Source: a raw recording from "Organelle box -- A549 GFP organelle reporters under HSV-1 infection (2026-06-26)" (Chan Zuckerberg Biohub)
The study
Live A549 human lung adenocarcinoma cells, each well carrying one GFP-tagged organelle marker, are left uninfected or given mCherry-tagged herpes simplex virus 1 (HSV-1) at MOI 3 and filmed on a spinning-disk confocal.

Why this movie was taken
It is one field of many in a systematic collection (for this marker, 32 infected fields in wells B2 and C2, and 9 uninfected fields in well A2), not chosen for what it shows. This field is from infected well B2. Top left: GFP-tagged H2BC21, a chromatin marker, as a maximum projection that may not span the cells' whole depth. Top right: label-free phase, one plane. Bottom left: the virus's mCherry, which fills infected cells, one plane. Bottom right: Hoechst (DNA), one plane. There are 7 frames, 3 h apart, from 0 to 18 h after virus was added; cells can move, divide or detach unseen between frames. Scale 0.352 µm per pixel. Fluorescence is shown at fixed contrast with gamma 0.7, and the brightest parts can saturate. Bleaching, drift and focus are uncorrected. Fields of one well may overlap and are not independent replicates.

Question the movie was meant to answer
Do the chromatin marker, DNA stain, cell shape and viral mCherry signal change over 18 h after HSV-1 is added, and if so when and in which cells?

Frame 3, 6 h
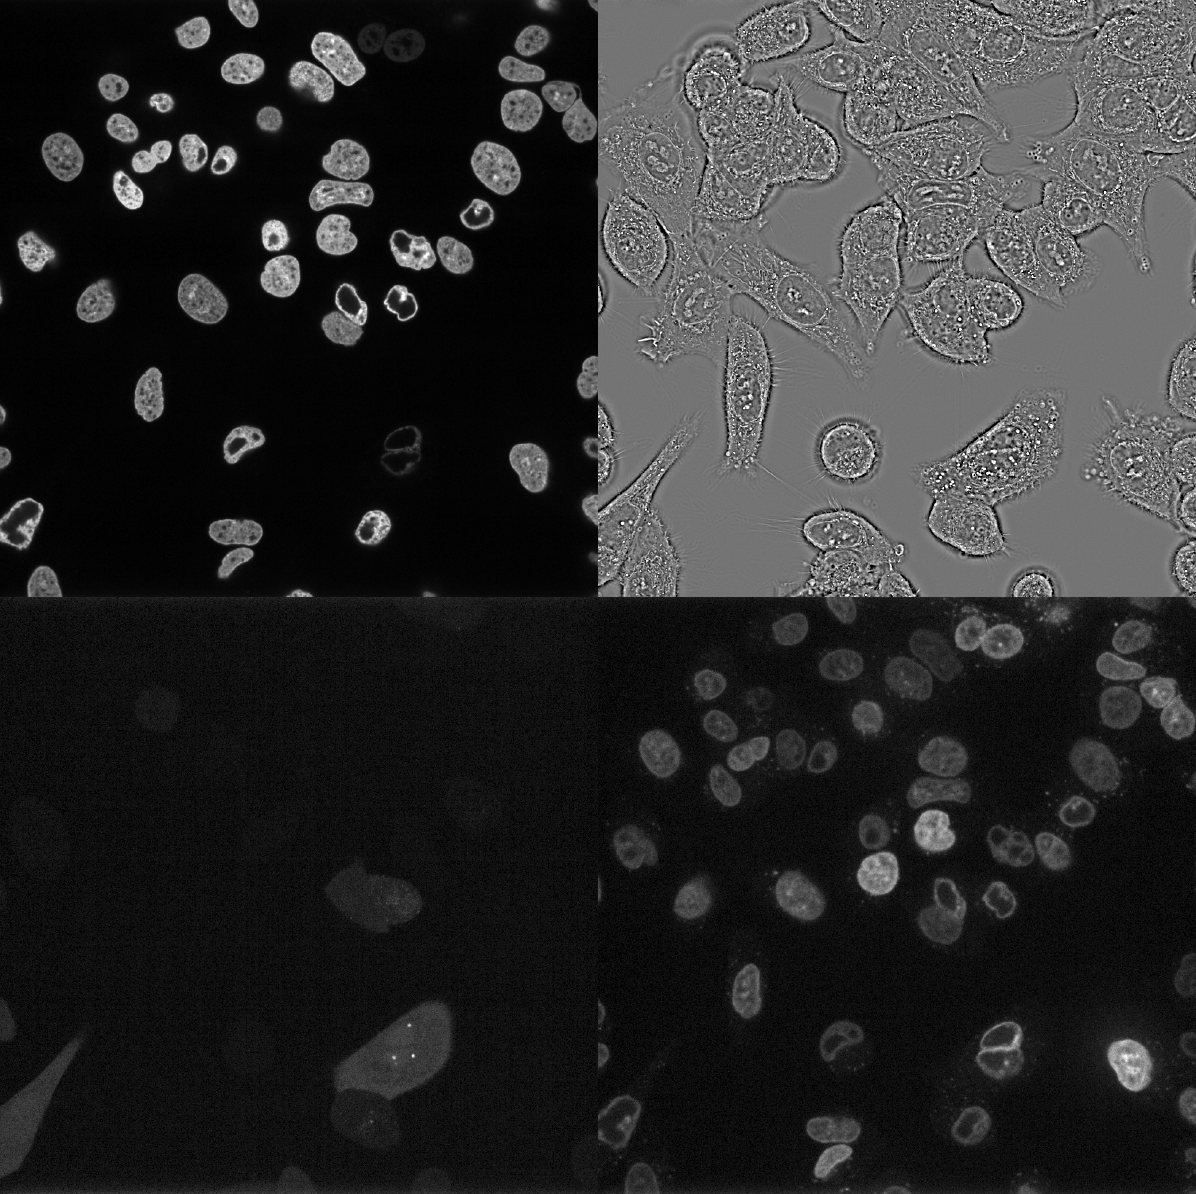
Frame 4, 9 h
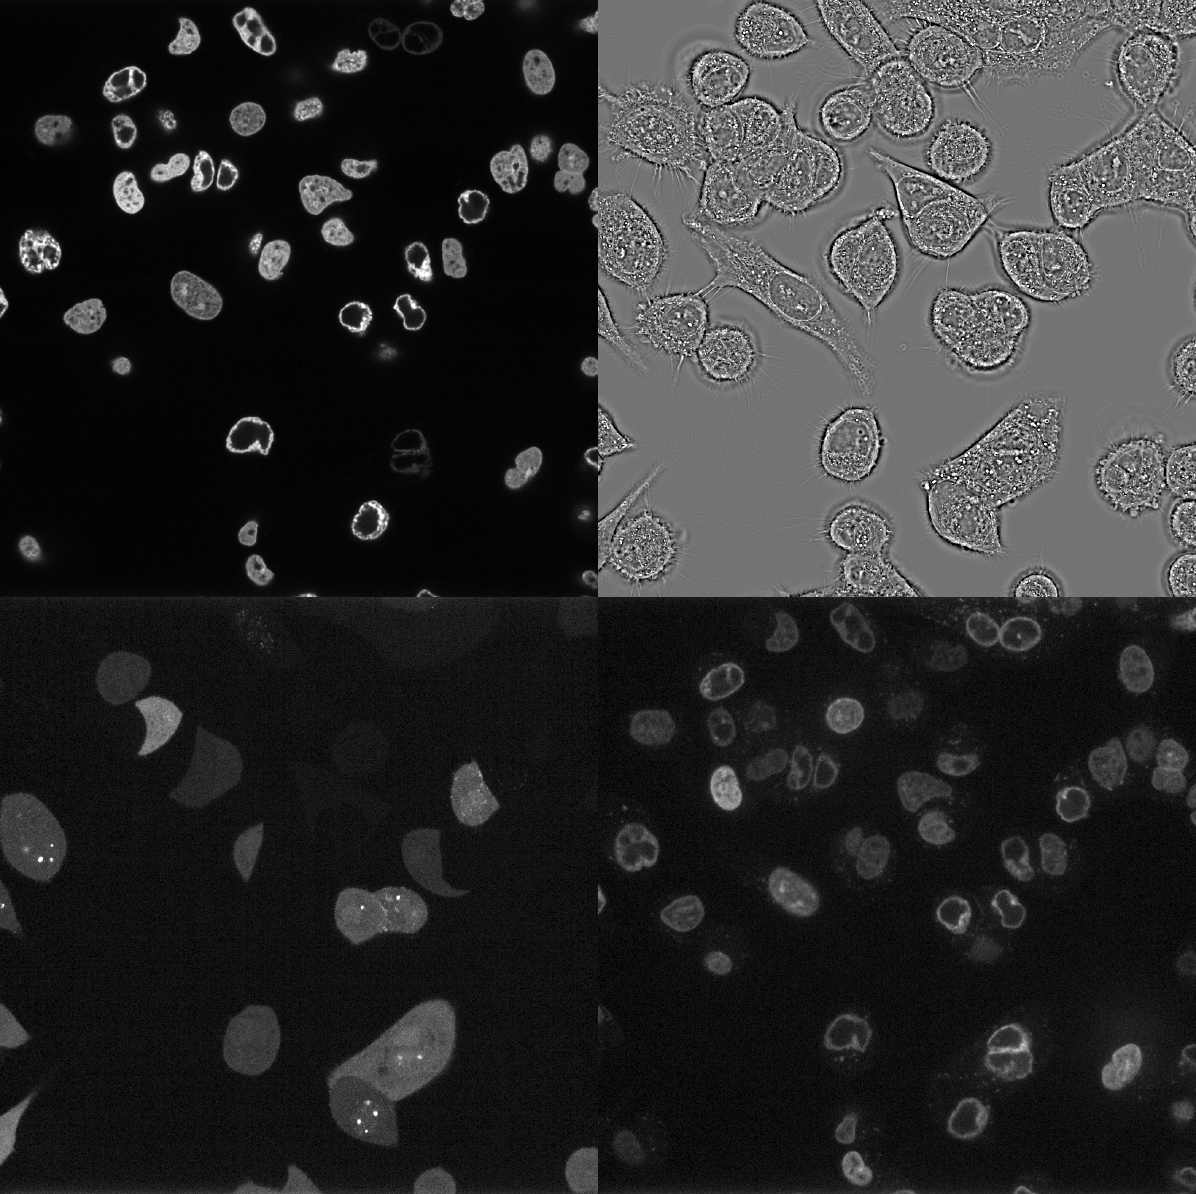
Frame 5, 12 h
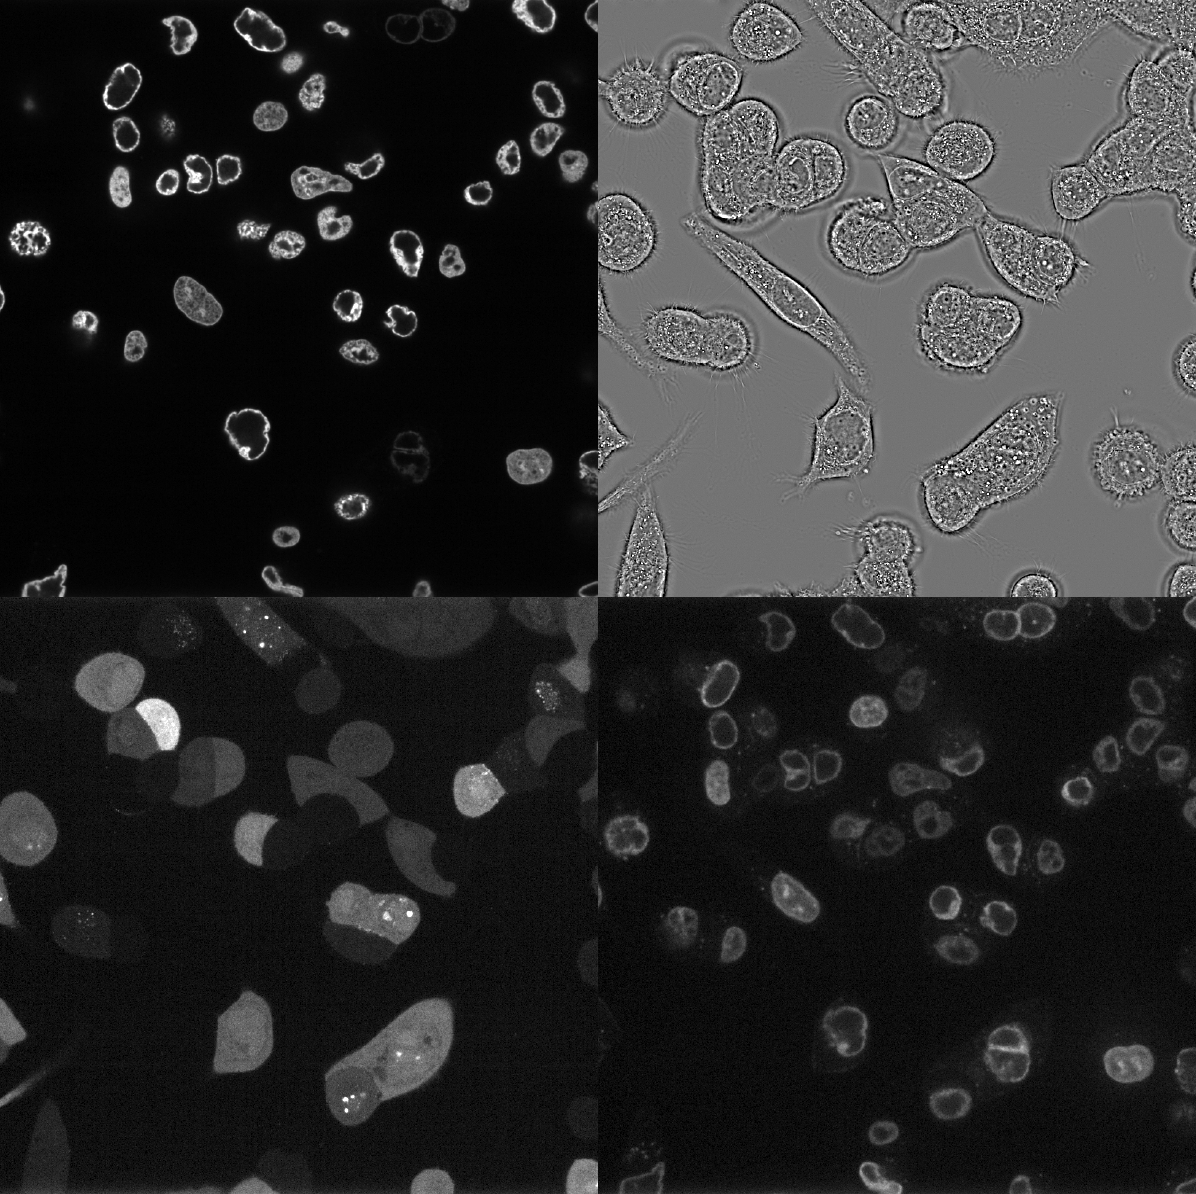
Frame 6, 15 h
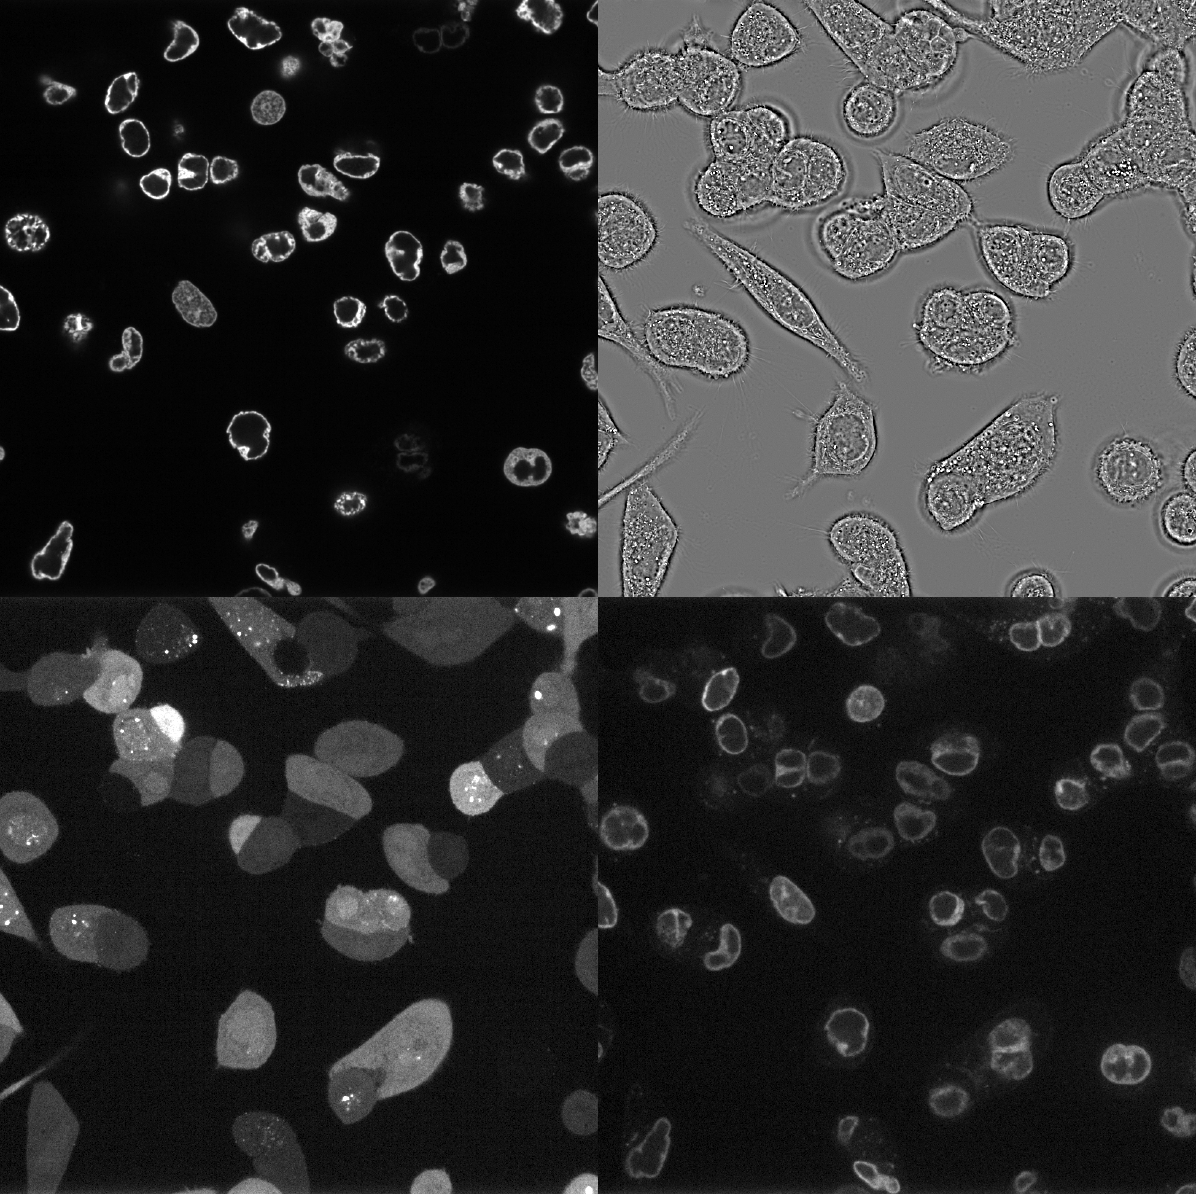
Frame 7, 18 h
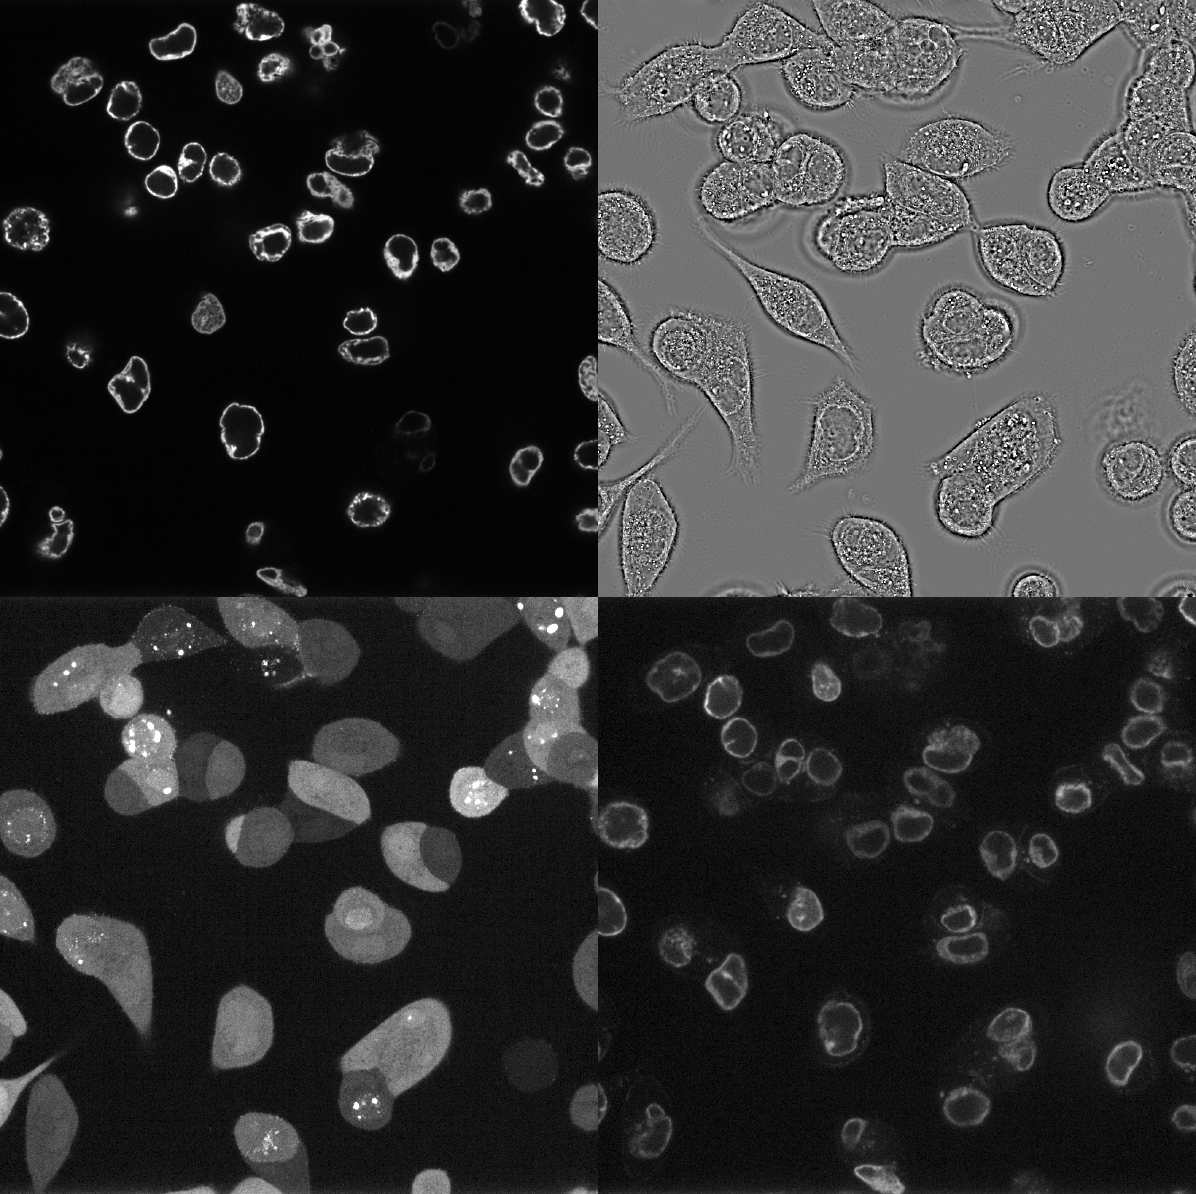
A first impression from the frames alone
Large-scale chromatin displacement comes before conspicuous viral reporter signal. About a dozen nuclei are hollow or cavitated at 6 h when mCherry is clear in only a handful of cells. The delayed cell shows the order best: large H2B-free cavities with only a trace of mCherry at 15 h, then a thin rim and faint mCherry at 18 h. Replication compartments probably grow before the reporter accumulates or matures. Host chromatin pattern could therefore be an earlier single-cell readout of infection than the virus's own tag. Reporter kinetic class, fluorophore maturation and the detection threshold could all produce the lag.

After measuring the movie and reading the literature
Hollowed nuclei already carry faint viral signal
Nuclei hollowed out by herpesvirus look as if they lack the virus's red signal at 6-9 hours, but measured against uninfected cells nearly all already carry a faint red signal, and about half of the followed cells turned faintly red at least one 3-hour frame before a large hole was seen.

The tests that would settle the cause, minute-scale frames and viral replication markers, cannot be run here. What can be tested is whether hollow nuclei really lack reporter signal, and in which order the two appear at 3 h sampling.

Herpes simplex virus replication pushes host chromatin to the nuclear rim. The first reader saw about a dozen hollow nuclei at 6 h beside a few red cells and proposed that chromatin moves first. The hollow nuclei are real: 8 of 40 measured nuclei at 6 h, about 12 by eye. Uninfected fields stay near 1%.

The missing reporter is mostly a display effect. With gamma removed and background subtracted, 8 of 8 hollow nuclei at 6 h and 14 of 14 at 9 h exceeded the 99th percentile of uninfected nuclei. One unit of signal is about two displayed grey levels. A stricter local background gave the same result in this field, and 39 of 40 hollow nuclei across four fields at 6 h.

The delayed cell is a tie: neither sign through 12 h, both at 15 h.

Of 97 tracks with an onset in four infected fields from two wells, mCherry came first in 56, both appeared together in 41, and the cavity came first in 0. The GFP maximum projection can hide early cavities and so inflates the first number: single-plane Hoechst gave 40, 57 and 0. The conclusion that survives is that cavity-first is rare, not an exact lead for mCherry. Of 90 cells turning hollow, 49 were positive one frame earlier.

Some measurements go the other way. Looser control limits gave 1 (GFP) or 4 (Hoechst) cavity-first tracks. Dropping the two-frame rule gave 1-3. The clearest candidate, in C_2_11, has a large hole at 6 h with mCherry just under the limit, then is out of focus. Control tracks give false onsets in 3 of 49, so these few are not distinguishable from error. When only bright mCherry counts (25 units), the cavity comes first in 59 tracks. The literal title, before conspicuous signal, therefore holds; the proposal that chromatin reads out infection earlier than the tag does not, for these fields.

Concurrent compartment growth and H2B displacement, following ICP4 foci, is published (PMC6832731). Red-reporter onset varying by over 3 h between cells is too (PMC5671993). No paper accompanies the data. That the cavities are replication compartments is inferred, and expression, maturation and detection cannot be separated. Order within 3 h in the tied cells is open.

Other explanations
1. Cavities generally precede reporter onset: about 5%. 0 of 97 by the primary rule, 1-4 under variants, near the control false-onset rate. It could hold within 3 h in tied cells.
2. Slow mCherry maturation or late expression delays bright signal: plausible contributor, untested; the record gives no promoter.
3. Haze or neighbouring cells make hollow nuclei falsely positive: tested with a local ring background. Totals barely move (GFP 51/45/0, Hoechst 35/60/1), and faint signal follows single-cell outlines. Values near 0.5-0.7 remain uncertain.
4. GFP bleed-through into mCherry: control GFP nuclei average 0.01-0.09 per frame, so not enough.
5. The GFP maximum projection hides early cavities and favours mCherry-first: partly true. Single-plane Hoechst moves mCherry-first from 56 to 40 and ties from 41 to 57, cavity-first stays 0. Hence the exact share of mCherry-first cells is soft.
6. Nucleoli or defocus mimic cavities: explains isolated 0 h hits and the roughly 1% control rate, not the growing rims.

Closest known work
PMC6832731 (opened), nearest: live HSV-1 EYFP-ICP4 with Hoechst in Vero and H2B-ECFP in B cells; ICP4 foci at 2 hpi, a large compartment from about 4 hpi (after 7.5 hpi in B cells), H2B displaced to the rim concurrently with compartment growth. Same: H2B/Hoechst marginalisation. Differs: immediate-early reporter inside the compartment, other cells, 5-10 min frames; no timing against a whole-cell reporter in the passages read. Left as new here: only the per-cell timing against this mCherry in A549, a property of the reporter and its detection limit.
PMC5671993 (passages): CMV-promoter mCherry-NLS HSV-1 at MOI 5, per-cell onset mostly 100-300 min, differing by over 3 h between cells. No chromatin pattern timed in the passages read.
PMC10901367 (passages): early YFP and late mCherry-VP26 reporter; the interval between them varies widely.
PMC7948757 (passages): eYFP-ICP0/gC-mCherry stages; no passage found timing chromatin.
PMC5378911, PMC5473834, PMC8673650 (search abstracts only): chromatin marginalisation and capsid transport.

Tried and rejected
A first segmentation with coarser closing merged neighbours; with it 1 hollow nucleus in C_2_11 at 6 h was mCherry-negative and the other hollow nuclei were positive. The delayed cell as proof of order: a tie. mCherry cut-offs 0.51-40 scanned: cavity-first becomes the commonest order from 25 units (GFP; 42 against 39 ties already at 15) and from 10 units (Hoechst). Single-frame onset and local background run. Not run or not possible: minute-scale frames, ICP4/ICP8 staining, another reporter, the other 28 infected fields. Nearest-neighbour tracks over 3 h can swap cells and were not all checked by eye.

